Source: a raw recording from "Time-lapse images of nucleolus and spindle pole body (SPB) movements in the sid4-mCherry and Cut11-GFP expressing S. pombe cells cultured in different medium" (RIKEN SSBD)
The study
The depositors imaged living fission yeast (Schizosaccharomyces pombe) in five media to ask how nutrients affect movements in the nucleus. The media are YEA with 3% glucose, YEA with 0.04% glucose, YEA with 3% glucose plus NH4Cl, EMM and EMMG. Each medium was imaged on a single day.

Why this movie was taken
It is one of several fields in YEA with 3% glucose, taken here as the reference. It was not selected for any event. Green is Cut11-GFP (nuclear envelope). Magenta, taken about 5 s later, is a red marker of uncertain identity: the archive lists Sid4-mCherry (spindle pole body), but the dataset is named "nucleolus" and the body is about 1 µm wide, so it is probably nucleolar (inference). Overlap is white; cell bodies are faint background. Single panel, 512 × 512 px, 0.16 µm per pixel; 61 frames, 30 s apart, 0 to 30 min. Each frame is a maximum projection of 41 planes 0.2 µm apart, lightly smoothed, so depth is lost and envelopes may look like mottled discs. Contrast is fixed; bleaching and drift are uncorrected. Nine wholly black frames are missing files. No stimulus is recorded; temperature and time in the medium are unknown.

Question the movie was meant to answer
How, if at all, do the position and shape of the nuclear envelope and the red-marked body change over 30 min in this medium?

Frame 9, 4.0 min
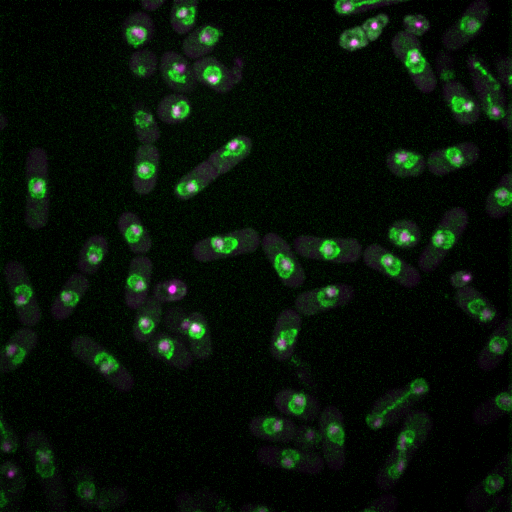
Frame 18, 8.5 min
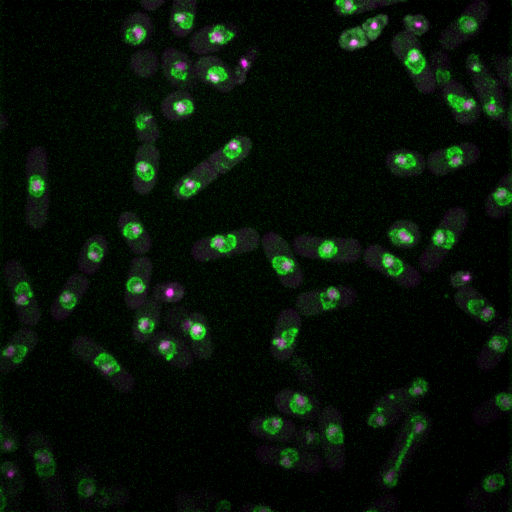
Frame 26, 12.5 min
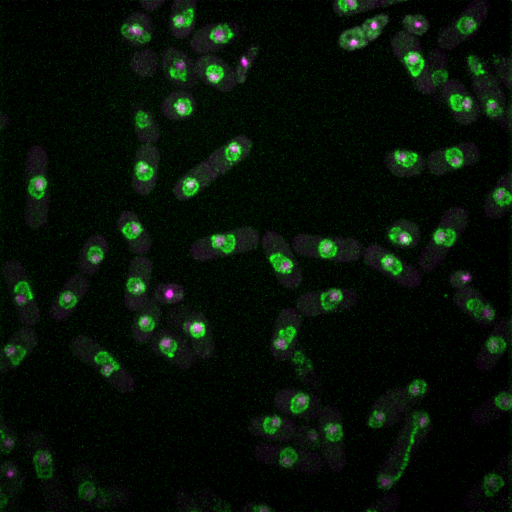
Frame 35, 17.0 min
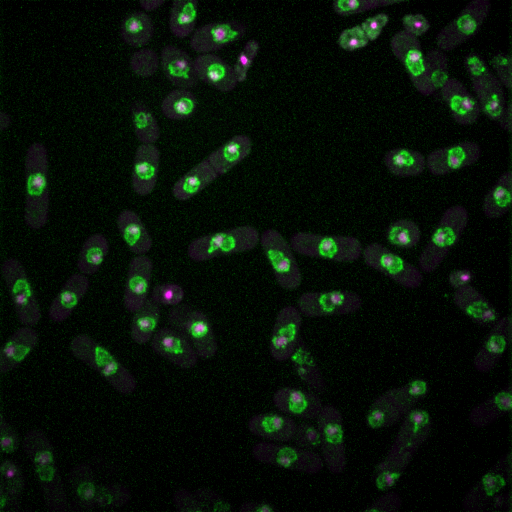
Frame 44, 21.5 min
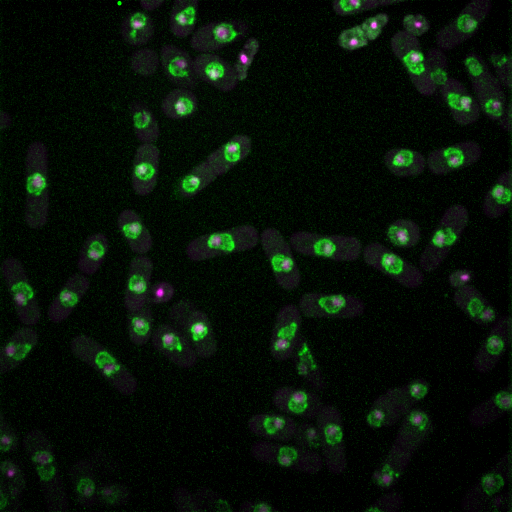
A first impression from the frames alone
A ragged Cut11 structure with no clear marked body emerges beside a healthy cell. The notes do not mention it. A faint Cut11 haze is present by 2-4 min. It brightens from about 11 min, looks briefly ring-like near 14.5 min, is a ragged triangle by 18.5-20.5 min, and is a narrow, spotty strip by 30 min. Nearby nuclei do not brighten with it, so bleaching or a global focus change does not explain it. It never shows the smooth rim and broad marked body of its neighbours. It could be a collapsing nucleus in a dying cell, Cut11 membrane that has lost its nucleolus, or a loose cell rolling into the imaged depth. The last is the simplest reading, but the continuing shape change and missing marked body are unexplained.

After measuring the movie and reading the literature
A loose yeast cell probably rises into view
One ragged green patch beside a healthy yeast cell is most likely the nucleus of a neighbouring cell moving into the depth being imaged, and the red-marked body it seemed to lack does appear later.

The deciding test cannot be run: the original z planes are not here, so movement in depth is inferred. The account below rests on one cell.

The Cut11 patch is real. It is a faint haze at first, brightens from about 11 min, and becomes open, triangular, then narrow and two-part. Its summed Cut11 rises roughly eightfold while both measured neighbours lose 5-11%, so bleaching and global focus change are excluded, as the first reader said.

Two parts of the description change in the red channel. A rod-shaped cell body emerges around the patch, its apparent width growing from 1.6 to 2.6-2.8 µm. The marked body is not missing: it appears from about frames 29-30 and stays, at about a third of the neighbours' brightness. It reaches half its final level at about 20 min, against 13 min for both cytoplasm and Cut11, and comes last at all five thresholds tested. This fits a slab that first grazes a cell and then reaches deeper. Cytoplasm ends at half the neighbours' level, so the cell is probably never fully inside the stack (inference).

A maximum projection of a limited stack could therefore produce both the apparent emergence and the ragged look. Patchiness is not damage in itself: normal nuclear pores are sparser over the nucleolus, and normal envelopes deform. The healthy cell above also has a two-part nucleus.

Other movies give limited support. In field 7 one nucleus passes from a ragged, red-less patch to a near-complete disc, and a second appears mottled after being absent. In field 11 one cell shows red-less patches that never resolve. Thus 2 of 4 opened movies contain similar entries. A screen of five movies flagged 12 late-appearing nuclei, mostly sideways movement or division, but it missed the target and is not a census.

Several results do not favour this reading. The cell edge does not sharpen as it brightens. The outline keeps changing after the cell body plateaus, with solidity 0.80 against a median of 0.95, though inside the range of 33 objects. Another cell entering the main movie shows red first with little Cut11, so the order seen here is no general rule.

I put partial entry into the imaged depth at 88%. A truly misshapen nucleus in the arriving cell, or a dying cell, is not excluded without stacks and a viability marker. The record does not mention the object and no source paper was found. The first reader's simplest reading is supported; its main anomaly, the missing marked body, is not there.

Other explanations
1. Collapsing nucleus in a dying cell, about 5%. For: low solidity, changing outline. Against: all signals rise and a red body persists. Untested: no viability marker. 
2. Cut11 membrane that has lost its nucleolus, about 1%. Against: red body visible from about frame 29-30. The red marker's identity is itself uncertain. 
3. Real gain of fluorescent protein in a stationary cell, about 2%. Against: cytoplasmic red signal and apparent width rise at least as early as Cut11. 
4. Global focus change or bleaching, under 1%. Against: both measured neighbours fade. 
5. An arriving cell whose nucleus is also truly misshapen: about 15%, a subset of the best explanation, not excluded by a projection. The upper neighbour is also lobed.

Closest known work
Nearest opened: PMC8967992 (passages read). Fission yeast nuclear pores cluster and are less dense over the nucleolus. Same: patchy pore-protein signal, weaker by the nucleolus, can be normal. Differs: 3D super-resolution, no entry into the imaged depth. 
PMC8015250 (passages read): its introduction notes microtubule-dependent deformation of the normal nuclear envelope. Same: shape change need not mean death. Differs: about nuclear positioning. 
PMC13201548 (passages read): envelope protrusions and abnormal nuclei under nitrogen starvation. Differs: starvation and autophagy markers. 
PMC5943362 (opening only, a check, not opened): automated focus control in yeast time-lapse; a lead only. 
Nothing is left as new.

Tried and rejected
Bleaching or global focus change: neighbours fade. Missing red body: rejected at high red gain. Display gamma: intensities linearised, rise remains. Red-area threshold in the window (1,088 to about 1,711 px) included adjacent cells; not used. Shape metrics as proof of damage: partial sampling may itself lower solidity (inference; not simulated). Field 7 cytoplasm box drifted off its cell, so its timing was not used. Automated screen for entering nuclei: missed the target, so used only to find examples. A general "cytoplasm, envelope, red body" entry order: dropped, since one other entering cell showed red first.

